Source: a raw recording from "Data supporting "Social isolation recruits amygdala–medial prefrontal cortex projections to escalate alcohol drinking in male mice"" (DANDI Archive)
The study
The authors image amygdala or medial prefrontal neurons in male mice before or during social isolation, in cued drinking and resident-intruder tasks, and ask how isolation and the amygdala-prefrontal pathway affect alcohol drinking and neural responses to alcohol and social contact.

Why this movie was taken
It is one of many trial recordings, not chosen for what it shows. A freely moving mouse (Cohort13b-M3-2), during isolation, is offered 15% alcohol and water (trial 6 of 30). Prelimbic cortex is filmed by one-photon miniscope through a GRIN lens; GCaMP7f brightens when a neuron is active. Left: background-filtered fluorescence. Right: rise above each pixel's 25th percentile in this clip (a difference, not dF/F), so activity lasting most of the clip is hidden. Clip 0-59.7 s, 200 frames, about 0.3 s each (3 raw frames averaged). Cue light at 9.8 s. Amygdala axon terminals are stimulated optogenetically; light times not stored. Water licks 21.3-23.7 and 53.9-56.0 s; alcohol licks 28.0, 31.9-38.5 and 43.7-49.0 s. No scale; motion and bleaching uncorrected, so shifts can mimic signal in the right panel.

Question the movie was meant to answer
Does activity in the imaged prefrontal field change around the cue or drinking on a stimulation trial, and if so where and when?

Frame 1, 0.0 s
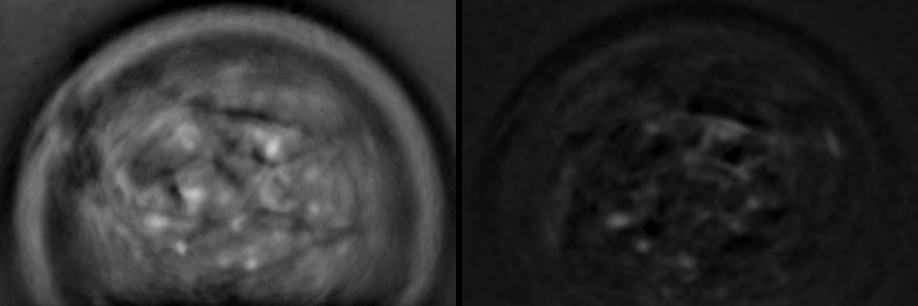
The prelimbic cortex beneath the lens contains mostly excitatory pyramidal neurons, mixed with inhibitory interneurons and threaded by blood vessels. When a neuron fires, calcium enters through voltage-gated channels and GCaMP7f brightens within a fraction of a second, then fades more slowly as calcium is cleared, so each glow reports a recent burst rather than single spikes. Amygdala axons reach this area and, in other work, are largely glutamatergic, exciting pyramidal cells but also recruiting interneurons that can hold them back. Driving those terminals could therefore raise or lower local firing, and the trial asks whether this, the cue or drinking changes activity in an isolated mouse.

The network is now in its pre-cue state, almost ten seconds before the light and with no licking recorded. Rounded bright patches in the filtered view are probably somata or clusters of them, and the dark branching lines between them are probably vessels that absorb the light. Only a few compact spots, mainly toward the lower left of the tissue, rise modestly above their own baseline, which fits sparse spontaneous firing. The crescent along the upper vessel, paired with dark edges, more likely reflects a small tissue shift than active cells. Steadily firing neurons would be hidden by the subtraction.

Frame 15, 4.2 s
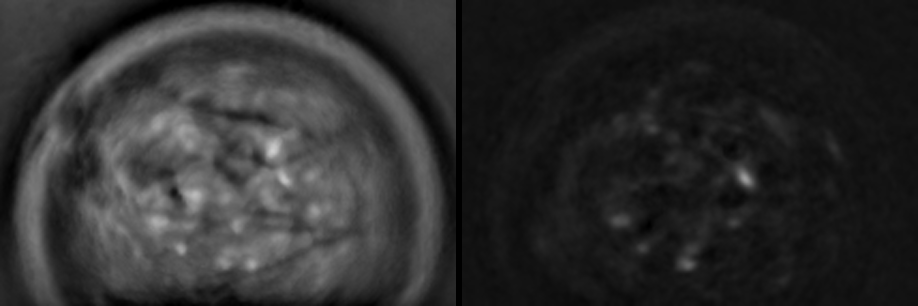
Individual prelimbic neurons are firing at different times, with no sign of the whole population being driven together. The clearest is a cell right of centre, below the bright patch under the upper vessel. Its GCaMP7f signal starts to emerge around 2.4 s and climbs through 4.2 s, when it also stands out in the filtered view. A rise lasting over a second suggests calcium building up through a train of spikes, since one brief burst would peak sooner. Its elongated shape may include a proximal dendrite or a neighbouring cell.

A second cell near the lower edge brightens from about 2.1 s, peaks near 3.3 s and then dims, while the lower-left cell fades after about 2.1-2.7 s, probably as calcium is cleared. The crescent by the vessel and its dark edges fade together, which supports a tissue shift. All this precedes cue and licking, so it is probably spontaneous or tied to unrecorded behaviour, although unlogged terminal stimulation cannot be excluded.

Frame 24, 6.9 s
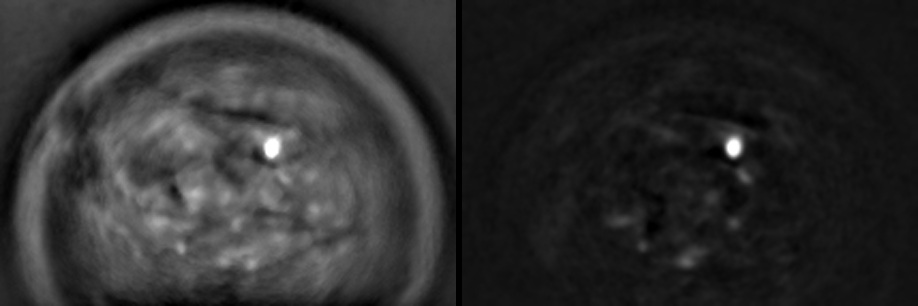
A single prelimbic neuron, the bright patch just under the upper vessel, has entered a strong, sustained bout of firing. It sits at its baseline at 4.2 s, begins to rise by 4.8 s and climbs until it reaches the top of the display range near 6.3 s, so its true peak and any further change to 6.9 s are hidden. GCaMP7f responds much faster than this climb of at least 1.5 s, so calcium is probably entering with repeated spikes faster than the cell can clear it. The compact, rounded signal stays in place, which fits a soma and is hard to explain by movement. The crescent and dark edge that return along the vessel by 6.0 s do suggest a renewed tissue shift.

The elongated cell below it fades after about 5.1 s, as expected if its firing has slowed, though filtering beside so bright a cell may exaggerate the drop. The handover does not show that one inhibits the other. Most other cells change little, so activity remains sparse. The cue is still three seconds away and cannot have triggered this bout; terminal stimulation remains possible.

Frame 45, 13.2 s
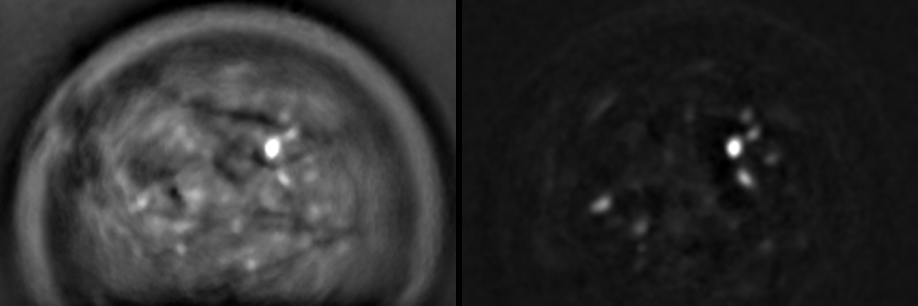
A small, scattered set of prelimbic neurons becomes active after the cue at 9.8 s, but the population as a whole does not. The elongated cell below the brightest soma is near baseline at 9.9 s, starts to rise at 10.2-10.5 s and climbs in steps to 13.2 s. By 12.0 s, neighbours above and to the right of that soma have joined, as has a cell at the far lower left. The right-hand neighbour is already dimming by 13.2 s, while the far-left cell has climbed to a high level. These staggered starts, from about half a second to two seconds after the light, fit a cue, orienting or movement response better than one synchronous terminal-driven volley. Chance remains possible, since the elongated cell also fired before the cue.

A separate lower-left group rose by 7.8 s, before the cue, and later faded at different rates. The brightest neuron stays active throughout; its clipped spot is smaller by 13.2 s, suggesting its calcium is starting to fall. No licking has begun.

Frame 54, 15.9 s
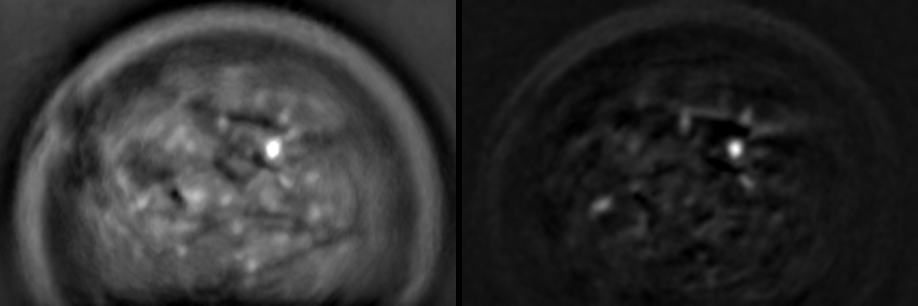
The small group of neurons that became active after the cue is now quieting, with calcium being cleared faster than new spikes bring it in. The elongated cell dims steadily from about 13.8 s and is weak by 15.6 s, its upper-right neighbour fades over the same period, and the far lower-left cell declines after 15.0 s. The brightest neuron is still well above baseline but shrinks slowly, so it is probably still firing at a lower rate, since GCaMP7f would fade sooner after a single burst.

Other cells are briefly active: a dim patch left of centre appears by 13.8 s and lasts about two seconds, and a small cell near the lower edge glows until about 15.0 s. Activity thus stays sparse and staggered, with no population-wide drive.

The bright and dark edges along the vessels and across the field at 15.6-15.9 s mark a tissue shift, perhaps as the mouse moves. The spot at the vessel's right end was already clear at 15.0 s, before that shift, so it is probably a cell; the left-end spot grows together with the shift and is not yet reliable evidence of firing. Licking has not begun.

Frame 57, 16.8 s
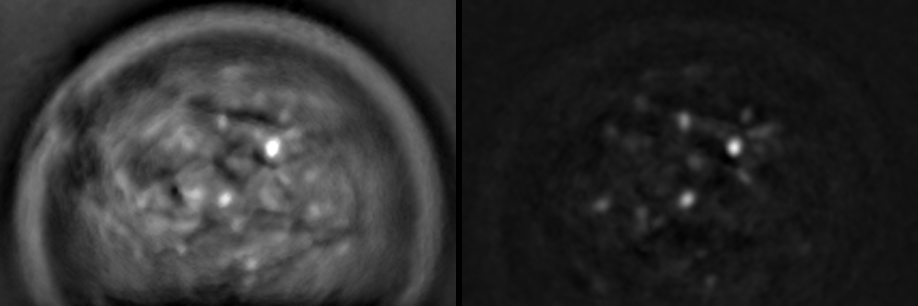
A previously quiet prelimbic neuron near the centre of the field, below and to the left of the brightest cell, has started a bout of firing. It is barely above baseline at 15.9 s, emerges at 16.2 s and is still brightening at 16.8 s, when it also stands out in the filtered view. A compact signal growing in place over about 0.6 s fits calcium building up in one soma through a short spike train, not tissue movement.

The vessel's paired edges largely vanish by 16.8 s as the tissue settles, yet the spot at the vessel's left end persists. My earlier caution about that spot now looks too strong: it may be an active cell. A faint round patch between the new cell and the brightest neuron is too brief to judge. The brightest neuron remains active, while the far lower-left cell keeps fading.

One cell starting seven seconds after the cue, before any licking, is more likely spontaneous or movement-related than cue-locked. It gives no sign of a synchronous terminal-driven response.

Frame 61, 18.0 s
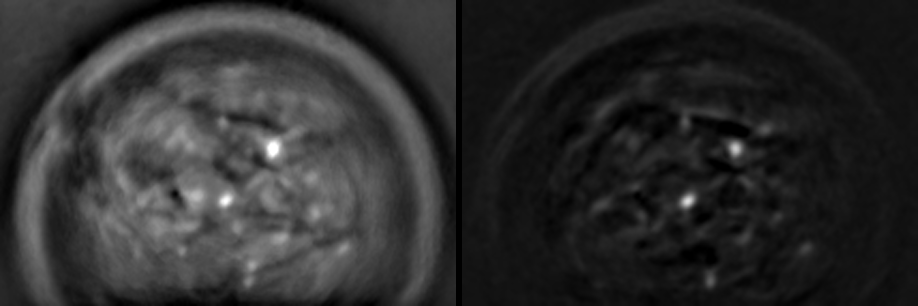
The central prelimbic neuron brings its bout to a peak while the long-active cell under the vessel quiets. GCaMP7f in the central cell keeps rising to about 17.4 s and holds through 17.7 s, so the climb lasts over a second, fitting a sustained spike train. The older cell shrinks and dims gradually over the same interval, as expected when calcium clearance outpaces new entry. The overlap does not show that one cell suppresses the other.

The spot at the vessel's left end keeps brightening to about 17.1 s with the tissue nearly at rest, which supports its being an active cell; its dimming by 18.0 s overlaps the next shift and may be partly displacement. The faint round patch near the centre is gone by 17.4 s. Small spots at the vessel's right end and far lower right emerge by 17.4-17.7 s, perhaps brief firing.

At 18.0 s, paired edges along the vessels mark a renewed tissue shift, so the dark patches and brighter lower-edge spot do not establish inhibition or firing. Activity remains sparse before licking, with no population-wide drive.

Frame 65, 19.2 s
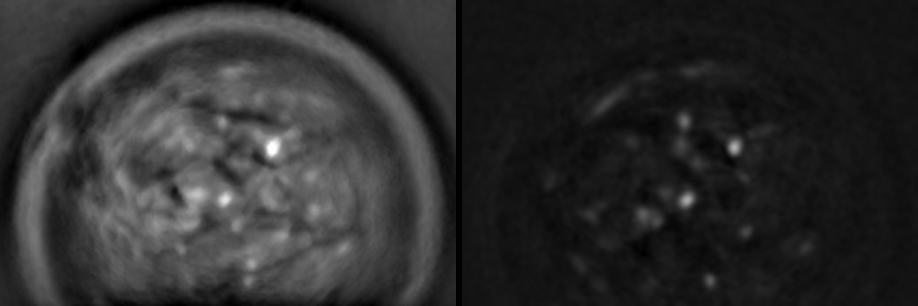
A few more prelimbic neurons join the sparse activity as the two dominant cells quiet. Two touching patches below and left of the central neuron emerge by 18.3 s, are clear at 18.6 s and persist at 19.2 s. They are probably two neighbouring somata firing close together, although the tissue shift obscures their exact start. Another dim patch, below the cell at the vessel's left end, appears at 18.9 s and strengthens by 19.2 s, which fits calcium beginning to build in a separate cell.

The central neuron and the one under the vessel dim slowly but stay well above baseline, suggesting reduced firing rather than abrupt silencing. The dark patches vanish by 18.6 s as the tissue settles, so they were displacement, not inhibition. The spots at the vessel's left end and lower edge survive, which supports real activity.

The first water lick is two seconds away, so approach or movement could contribute, but the scattered, weak recruitment still shows no population-wide drive.

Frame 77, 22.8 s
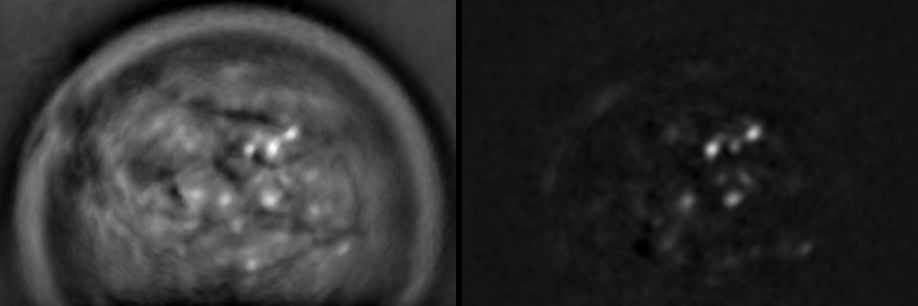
A local set of prelimbic neurons becomes active around the first water licks (21.3-23.7 s), while most earlier activity fades. The upper-right neighbour of the long-active cell is quiet at 20.4 s, visible at 21.0 s and bright from 21.6 s, so its rise starts just before licking and fits approach or lick preparation better than taste. The left neighbour follows, faint at 21.6 s and strong by 22.8 s, and a cell below brightens mainly after 21.6 s. These two could be responding to licking or water, though one trial cannot separate that from chance. An elongated cell between them starts by 20.4 s and wanes after 21.6 s.

The long-active and central neurons keep dimming, and the touching pair and the cell at the vessel's left end fade, probably as firing slows and calcium is cleared. A compact dark spot at lower left fits a neuron going quiet: the site has darkened gradually over about ten seconds and stays dark when the vessels are still, which displacement would not do, although a slow focus change could. Staggered starts again argue against one synchronous terminal-driven volley.

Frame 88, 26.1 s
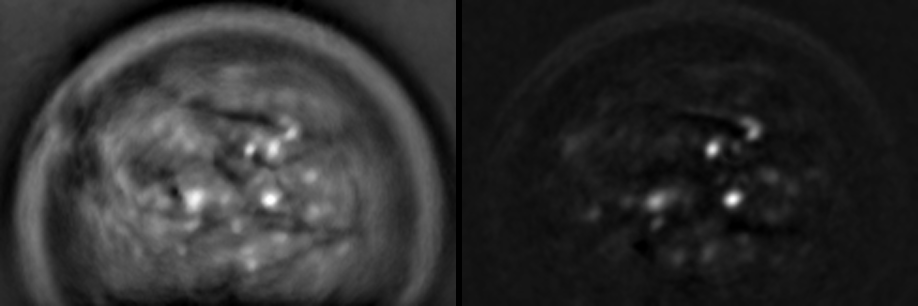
The prelimbic neurons active around drinking now separate in time. The upper-right neighbour of the long-active cell begins to dim by 24.0 s, about when water licking ends (23.7 s). The left neighbour peaks near 24.0 s, then declines slowly, probably as its firing slows and calcium is cleared; that timing fits a drinking-related bout. The cell below instead dips slightly at 24.0 s, then climbs to its brightest at 25.5-26.1 s, well after the last water lick. This weakens my suggestion that it follows licking; a later response to water, or movement before the first alcohol lick at 28.0 s, is possible.

The central neuron fades to near baseline. To its lower left, one cell fires briefly, appearing at 24.0 s and then waning, while a broader patch just above emerges by 25.5 s and strengthens, probably one or more overlapping somata. Vessel edges at 26.1 s mark a tissue shift, so the crescent there is not new firing. Recruitment remains staggered.

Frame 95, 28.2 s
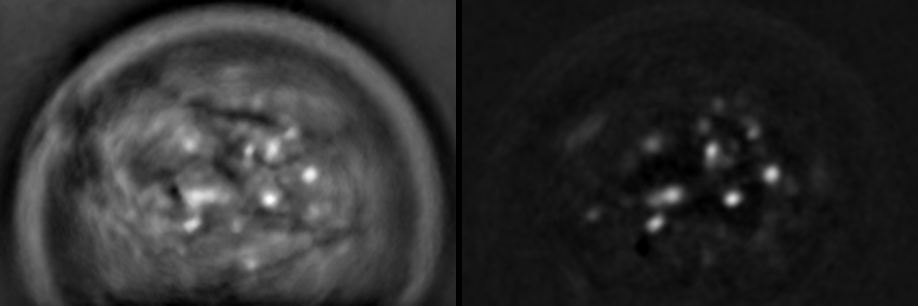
Several prelimbic neurons become active as the mouse begins to drink alcohol (first lick 28.0 s), in the most clustered recruitment so far. A cell at the right is clear by 27.6 s and brightens through 28.2 s, so its firing starts before the lick and fits approach or lick preparation rather than alcohol taste. The cell that fired briefly at lower left around 24.0 s rises again from 27.9 s, and a patch toward the upper left appears at about the same time. Those two straddle the lick, so movement, licking or first contact with alcohol could each contribute.

The broad patch beside them now looks like at least two somata, because its right part brightens from 26.4 s while its left part wanes. The cell that climbed after water licking peaks near 26.7-27.0 s, then dims, making a simple response to alcohol unlikely. The vessel edges settle by 27.6 s, so these compact rises are probably real firing. Unlogged terminal stimulation remains possible, but most of the field stays quiet.

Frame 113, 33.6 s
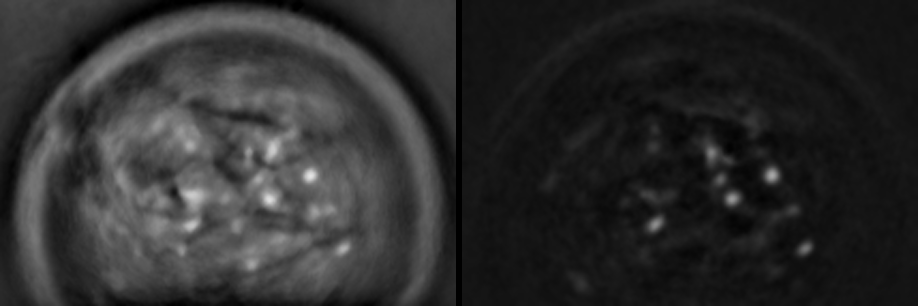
The recruitment around the first alcohol lick stays at its densest until about 30 s and then quiets, so the longer lick bout (from 31.9 s) begins against falling activity. The upper-left patch peaks near 28.8 s. The cell below the long-active neuron, probably the one that climbed after water licking, brightens again to a peak near 30.0 s. The right-hand cell dips at 29.1 s and peaks near 30.9 s. The neuron below and left of centre, fading since 28.5 s, starts a second bout at 30.9 s and peaks at 31.2 s. All dim through 33.6 s, so their firing was strongest in the pause between licks, fitting approach, repositioning or a delayed response to the first taste better than licking itself. The renewed peak weakens my case against an alcohol response in the lower cell. The neighbouring pair to the left fades from 28.2 s.

One cell at the far lower right, beside a vessel, is near baseline at 31.8 s and clear at 32.7 s in both views. It is the best candidate so far for lick- or alcohol-related firing, though one onset could be chance. A small central cell and another farther right are also active by 33.3 s, when a mild tissue shift returns. Nothing suggests synchronous terminal drive.

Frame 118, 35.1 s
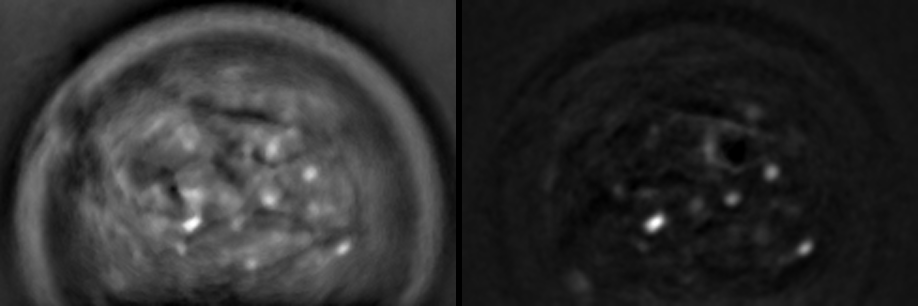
A prelimbic neuron below and left of centre fires much harder during alcohol licking, while cells recruited earlier keep quieting. This is probably the cell active near 24 and 28 s. It is still modest at 33.9 s, climbs from 34.2 s and is bright in both views by 34.8-35.1 s. This fits a spike train beginning about two seconds into the bout, so licking or alcohol could contribute, but the cell's earlier activity argues against an alcohol-specific response. The far lower-right cell stays active and dims slightly after 34.5 s, so it remains a lick-related candidate.

The right-hand cell and the one below the long-active neuron dim gradually, and the small central cell fades by 34.5 s, fitting only brief firing.

The long-active neuron's own site drops below its baseline from 34.2 s, even as vessel edges fade at 34.5-34.8 s. Its firing may have fallen, perhaps through local inhibition, but the tissue shift at 35.1 s exaggerates the drop. Mixed directions again argue against uniform terminal-driven excitation.

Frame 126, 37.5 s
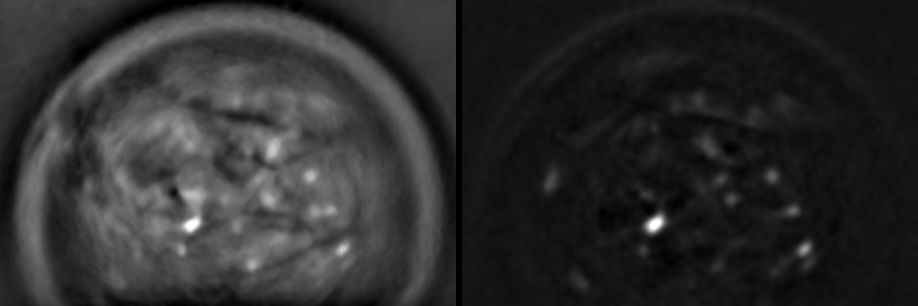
One prelimbic neuron, below and left of centre, keeps firing strongly through the alcohol lick bout while a few others join late. Its GCaMP7f stays bright from 35.1 to 37.5 s, longer than a single burst would last, so spikes are probably still replacing cleared calcium. The far lower-right cell brightens again to its own peak near 36.0 s, then loses about a quarter of its signal by 37.5 s although the mouse is still licking. Both overlap licking, but neither separates taste from movement, and the second is already falling before the bout ends.

Two small cells, one just above the dimming cell below the long-active neuron and one farther right, are quiet at 36.6 s and clear at 37.2 s. The same two sites also brightened together near 33.3 s, so this is a second joint bout, perhaps from shared input. Its start over five seconds into the licking makes a simple response to the first lick unlikely. A far-left patch brightens too, though tissue movement makes it less certain.

The long-active neuron's dark spot shrinks abruptly by 36.0 s as the vessel edges settle. That makes displacement the likelier main cause and weakens my suggestion of local inhibition. Recruitment remains sparse and staggered.

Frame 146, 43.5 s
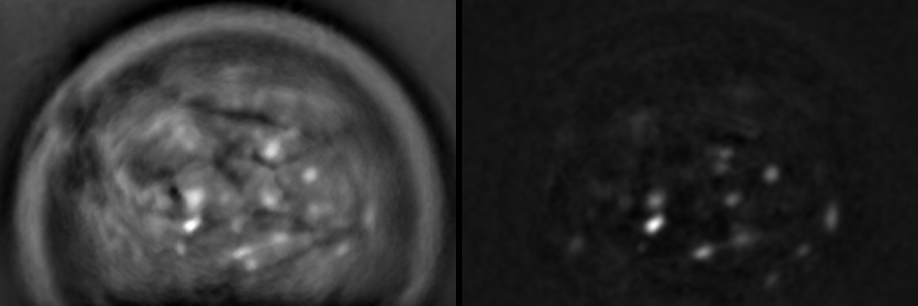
The prelimbic ensemble changes membership in the pause between alcohol lick bouts (38.5-43.7 s). The far lower-right cell is faint by 43.5 s, but it had been falling since about 36 s, and its decline shows no break at the last lick. Its fading is therefore not evidence that it tracks licking. The strong neuron below and left of centre declines slowly to 41.7 s, then rebounds to a second peak at 42.6 s, four seconds after the last lick. It must have fired again, which weakens my suggestion that ongoing licking sustains it.

That rebound belongs to a small joint event: the right-hand cell and the one below the long-active neuron rise at 41.7 s, and the strong neuron, the neighbour just above it and a cell at the far right follow by 42.3 s. Five cells starting within about 0.6 s, one to two seconds before the next lick, fit approach or lick preparation better than taste, although chance or unlogged stimulation remains possible. Near the lower edge, one cell appears at 39.3 s and fades as its neighbour takes over from 39.9 s and persists. Two small spots below the long-active neuron stand out at 43.5 s as vessel edges settle, too newly to judge.

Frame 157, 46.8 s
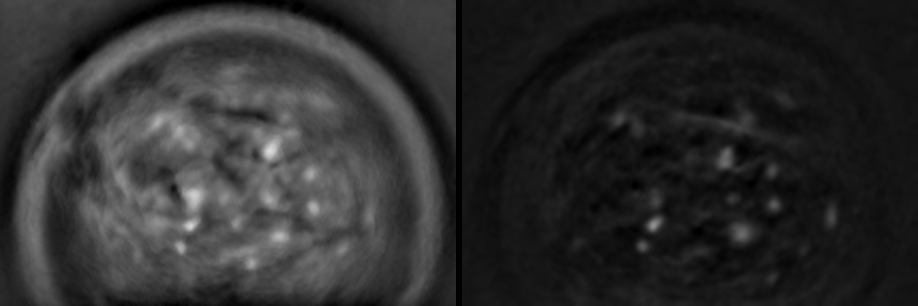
The second alcohol lick bout (from 43.7 s) brings another turnover of prelimbic cells rather than a shared rise. The strong neuron below and left of centre fades steadily through 46.8 s, as does the cell just above it, while the lower-edge cell is nearly gone by 45.6 s. Calcium clearance therefore outpaces entry in these cells even as the mouse licks, further evidence that licking does not sustain the strong neuron.

A broader cell to the right of the lower-edge cell is faint at 43.5 s, climbs from 44.7 s and is bright by 45.6-46.2 s. It fits a spike train linked to licking or alcohol. Smaller cells beside the strong neuron and below the right-hand cell join later. The far lower-right cell does not clearly recover, which weakens its case as a reliable lick- or alcohol-related cell.

Near the long-active neuron, a compact signal with a tail below stays bright from 44.7 to 45.6 s, then dims, probably reflecting real firing; the dark spot at 44.1 s and the change at 46.8 s coincide with tissue shifts.

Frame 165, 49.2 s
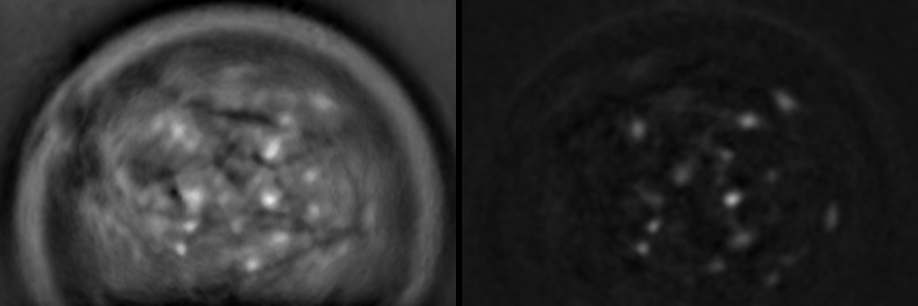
A prelimbic neuron well below the long-active site starts firing abruptly near the end of the alcohol lick bout (last lick 49.0 s). It is near baseline at 48.3 s, bright by 48.9 s and brighter still at 49.2 s in both views, so calcium probably enters with a rapid spike burst. It sits at the same place as the cell that rose after water licking and again in the pause before this bout. Its start about five seconds into the bout makes a response to the first lick unlikely; accumulated alcohol, licking or preparing to stop could each contribute.

The compact cell beside the long-active neuron fires a second burst: it had dimmed by 46.2 s, rises again at 47.1 s, peaks near 47.4 s and fades by 48.9 s. It lies just below and beside the long-active soma, so it is probably a neighbour rather than the same neuron. The broader lower cell dims slowly from about 46.2 s while licking continues, which weakens a sustained lick-driven response. A patch near the centre appears by 49.2 s, an upper-left patch stays active from about 47.4 s, and the cell at the vessel's right end strengthens from 48.9 s with little tissue shift, all probably real firing. The turnover remains staggered, without population-wide drive.

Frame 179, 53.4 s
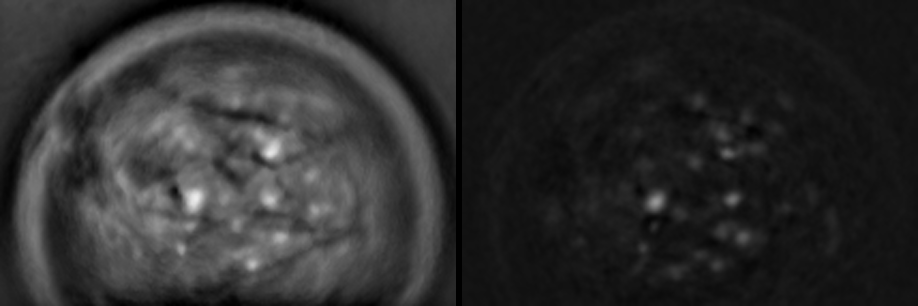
A prelimbic neuron below and left of centre starts firing abruptly as the mouse nears its next water lick (53.9 s). It is near baseline at 52.8 s and bright in both views by 53.4 s, fitting calcium entry during a rapid spike burst. It is not the strong neuron of the alcohol bouts, whose own site is now near baseline, but the neighbour just above it. That neighbour fired at the same place from 25.2 s and 42.0 s, also shortly before licking, so approach or lick preparation to either fluid is a better fit than alcohol taste. The dark ring just beneath may come from filtering rather than inhibition.

Just after the last alcohol lick (49.0 s), scattered activity is as widespread as it was near 28-30 s, though weaker: about ten sites are active around 49.5-50.7 s. The neuron that began near the end of licking peaks around 49.8 s, then dims slowly but stays above baseline. The cell beside the long-active neuron fires again, clear by 50.7 s and weaker from 52.8 s. A far lower-left cell and one at the lower edge peak near 50.7 s, then fade, while the upper-left patch quiets. The onsets remain staggered, without a shared terminal-driven rise.

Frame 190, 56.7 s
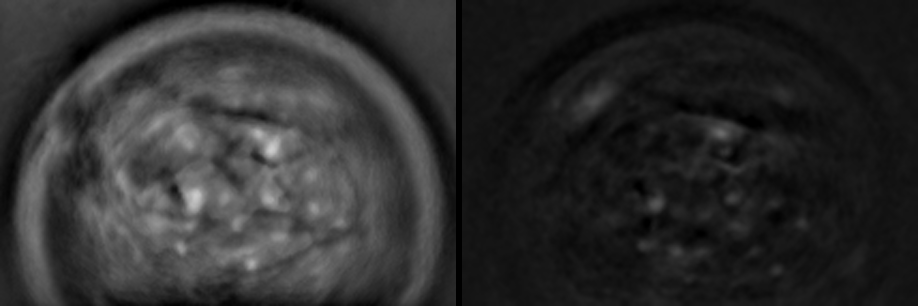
Prelimbic activity mostly winds down during the second water bout (53.9-56.0 s). The neuron just above the strong alcohol-bout cell is brightest around the first lick, then dims steadily through 56.7 s while the mouse is still drinking. This supports a link to approach or lick preparation over a sustained response to water. Its decline lasts about three seconds, slower than GCaMP7f would decay after one burst, so some spikes probably continue. The neuron that began near the end of alcohol licking also keeps fading, as do the lower-right cells. Unlike the first water bout, this one recruits no clear set of new cells.

The dark spot beneath the dimming neuron weakens along with it, which fits filtering better than inhibition. A broad patch near the upper-left lens edge grows from about 55.2 s. It could be out-of-focus activity, but its diffuse shape makes a focus change likelier. Between the long-active neuron and the vessel, a weak patch stays bright from 53.7 to 56.1 s with the vessel nearly still, so it is probably a cell firing at a low, steady rate; only its sharper edge at 56.7 s needs the tissue shift.

